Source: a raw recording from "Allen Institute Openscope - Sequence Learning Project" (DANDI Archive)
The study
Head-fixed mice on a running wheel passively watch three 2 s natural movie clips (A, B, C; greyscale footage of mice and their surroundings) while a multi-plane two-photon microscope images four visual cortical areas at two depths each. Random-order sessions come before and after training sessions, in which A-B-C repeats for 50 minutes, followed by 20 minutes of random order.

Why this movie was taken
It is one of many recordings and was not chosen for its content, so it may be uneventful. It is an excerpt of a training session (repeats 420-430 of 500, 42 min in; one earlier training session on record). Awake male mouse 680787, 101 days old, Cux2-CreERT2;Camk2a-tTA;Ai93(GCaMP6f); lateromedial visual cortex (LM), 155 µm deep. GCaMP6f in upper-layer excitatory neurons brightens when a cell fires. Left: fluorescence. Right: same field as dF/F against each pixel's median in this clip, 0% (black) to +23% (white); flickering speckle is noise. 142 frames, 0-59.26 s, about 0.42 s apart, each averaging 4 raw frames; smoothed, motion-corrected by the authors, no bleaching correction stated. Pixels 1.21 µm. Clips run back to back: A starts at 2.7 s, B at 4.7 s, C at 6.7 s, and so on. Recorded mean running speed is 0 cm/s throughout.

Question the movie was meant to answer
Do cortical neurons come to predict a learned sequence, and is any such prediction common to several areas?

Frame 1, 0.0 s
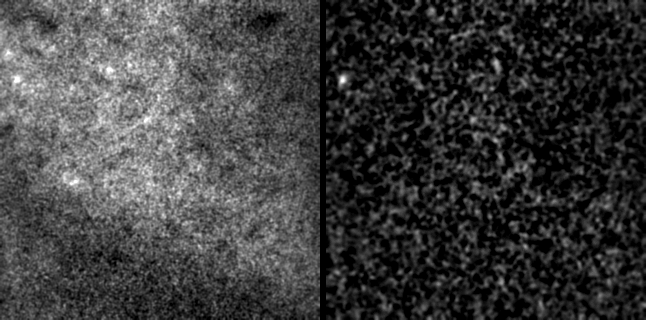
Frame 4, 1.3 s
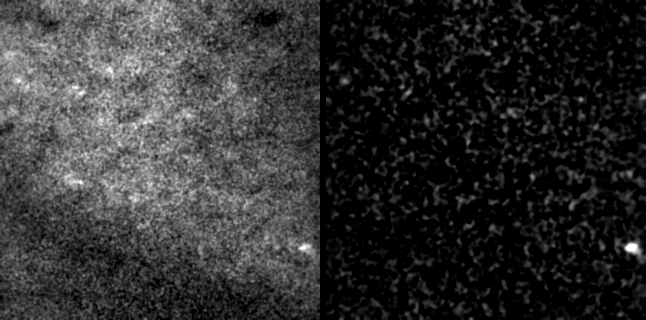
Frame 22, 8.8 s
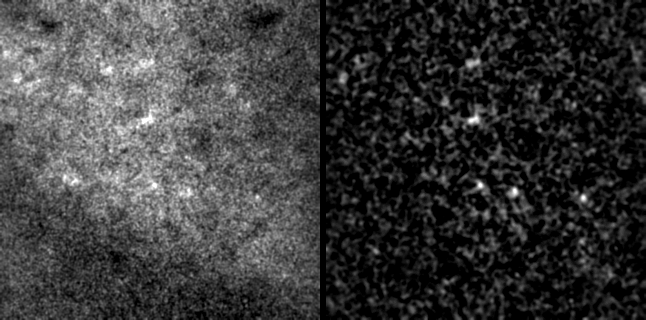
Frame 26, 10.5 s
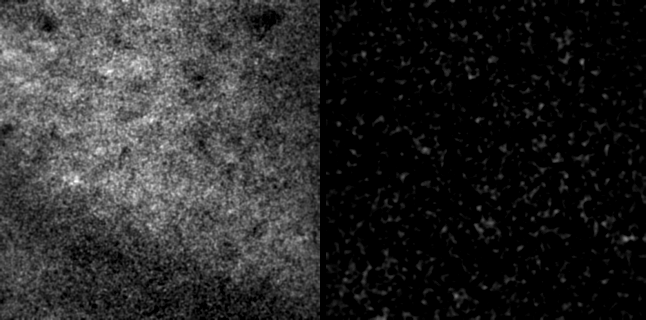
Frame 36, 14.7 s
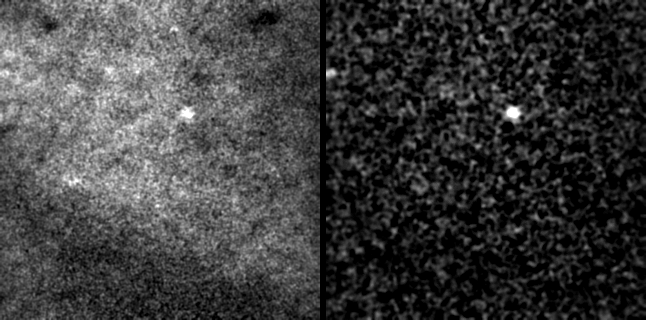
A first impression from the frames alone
Clip-locked cells may succeed or fail together, making some loop passes nearly complete and others nearly empty. Count each pass from the start of C to the end of the next A. The right-edge cell fires in passes 1, 4, 6, 7 and 10. The upper-centre cell fires in all but 3 and 8. The group below the centre is clear in 6, 7 and 10, with a weak patch at the 39.5 s position at 3.4 s in pass 1. The lower-left cell fires in 1, 5, 6, 7, 9 and 10. Passes 6, 7 and 10, and weakly 1, therefore contain all four, while 3 and 8 contain none. That is more all-or-none than four independent unreliable cells would usually give. The four fire at different moments over about 3 s, so one short burst cannot link them. Inference: a factor lasting seconds, such as arousal, gaze or a persistent network state, may gate the whole chain. The tissue is not simply silent in 3 and 8, because other cells fire. The grouping was found after the fact in ten passes. Weak sources below the centre at 51.7 s (pass 9) could blur it.

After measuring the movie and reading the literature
Movie-locked cells partly succeed and fail together
In one minute of imaging, 10 of 12 visual-cortex neurons locked to moments of a looping film tended to respond more strongly on the same loop passes as each other, but the effect was graded rather than all-or-none, repeated only weakly in the same mouse and not in two others, and resembles known shared changes in response strength.

A still mouse watched ten passes of a film loop while upper-layer neurons in visual area LM were imaged. The first reader saw four cells, each tied to a moment of clip C or A, succeed or fail together, and suggested a gate on the whole chain. What would test the cause (pupil, gaze, other planes, all 500 repeats) was not available; nothing below identifies it.

The event list is mostly right: three of four cells fire in exactly the passes listed. The fourth merges separate sources. Scored by single cells, 2 of 10 passes are complete and 2 of 10 empty; only the empty ones exceed independence (p=0.013 versus 0.13). So graded, not all-or-none.

Shared variation is present in this clip. Among 12 automatically found C- or A-locked cells, pass strength co-varies 3.3-fold above shuffles (p<0.001), 2.7-fold after detrending (p=0.004). Ten of 12 lean with the rest, one is opposite, one flat; no single cell or pass carries it. Against this, the eight cells other than the reader's four are not significant alone (p=0.28), and the all-cell nine-pass version is only 2.0-fold (p=0.03).

Processing is an unlikely source. The picture is a projection of one plane, four raw frames averaged, with a fixed median baseline per pixel; none of these links distant cells by pass, and the effect stays without background removal or with the global mean removed. Inactive sites and static tissue do not follow it, although weak image-similarity and sub-pixel trends exist. The one-minute excerpt matters most: ten passes make chance and slow drift hard to exclude.

Repetition is weak. The same field a day earlier gives 2.0-fold (p=0.03, 11 of 18 cells), V1 in another mouse 1.2-fold (p=0.31), PM has too few cells. Shuffled clips in the same mouse show none (p 0.12-0.69, 7 presentations each). Correlation across several seconds is consistent only in the main clip; elsewhere it is mixed in sign.

A chain is not needed for three of the four named cells: in shuffled order they respond at their own moment on 6, 6 and 7 of 7 presentations. Only 4 of 12 followed cells did so, so this cannot be extended to all.

Inference: shared response gain from arousal, or changed input from gaze. In mouse V1 a per-trial gain of movie responses correlates with pupil size (PMC8397766), and shared gain is well described (PMC4534383). Only the area and setting are new. The record reports nothing on it and no source paper was found.

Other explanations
1. Chance plus after-the-fact grouping in ten passes: about 0.25. For: other 8 alone p=0.28; complete passes not in excess; p=0.039 after quartet choice; weak repeat in 1 of 3. Against: automatic 12-cell result survives every single-cell and single-pass removal.
2. Gaze shifts, a subset of the shared factor, about 0.25 by itself. For: one opposite cell in the empty passes. Untested.
3. Gating of a recurrent or learned A-B-C chain: about 0.07. Against: three of the four named cells respond to their own clip in shuffled order (6, 6 and 7 of 7); late-to-next-early correlation crosses the boundary; (164,209) and lower-left fire in pass 9 without right-edge. Not excluded: upper-centre and most other cells were unreliable in shuffled order, which could reflect context, drift, depth (145 v 155 um) or matching error.
4. Focus, motion or detector gain: about 0.08. Against: inactive-site and static-tissue controls, no change without background removal or with global frame mean removed. For: weak image-similarity and sub-pixel shift trends.
5. Slow increase over the minute: contributes, not sufficient.

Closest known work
Nearest, PMC8397766 Marks & Goard 2021 (opened, passages read): repeated natural movies in mouse V1, per-trial response gain averaged over neurons, correlated with pupil size (r=0.31 for movies). Same: movie responses share a per-repeat gain. Left as new here: only the place and setting (LM, A-B-C loop) and one opposite cell; no mechanism.
PMC8397750 Xia et al. 2021 (opened, passages): time-locked V1 movie episodes with variable gain, heterogeneous across episodes. Differs: V1, mainly weeks.
PMC4534383 Lin et al. 2015 (opened, passages): shared multiplicative gain and additive offset explain much V1 trial variability. Differs: gratings, electrophysiology.
PMC9481246 Sadeh & Clopath 2022 (opened, passages): similarity of movie-repeat responses depends on pupil and behavioural state. Differs: Neuropixels, population similarity.
PMC5105162 Reimer et al. 2016 (opened, passages): seconds-long neuromodulator and pupil fluctuations in still mice. Differs: no movie responses.
PMC13738441 (not opened, abstract): fixational eye movements account for nearly all shared variability in marmoset foveal V1; supports the gaze rival.

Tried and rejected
All-or-none: not supported; counts run 0 to 4, complete passes 2 of 10, p=0.13. Chain gating: not needed for three named cells, not excluded for the rest. General activity: events from other sources do not follow the four-cell count significantly (C+A rho 0.38, p=0.28; B rho -0.44, p=0.24). Stable pair structure across days: r=0.02. Drop-one, background, window variants: effect stays. Shifting the pass boundary in the main clip: A start 3.0x, p=0.001; B start 3.1x, p=0.0005. My first draft called sharing in the other clips confined to 1 s and the effect clear in one recording only; checks do not bear out that wording, so both were changed.

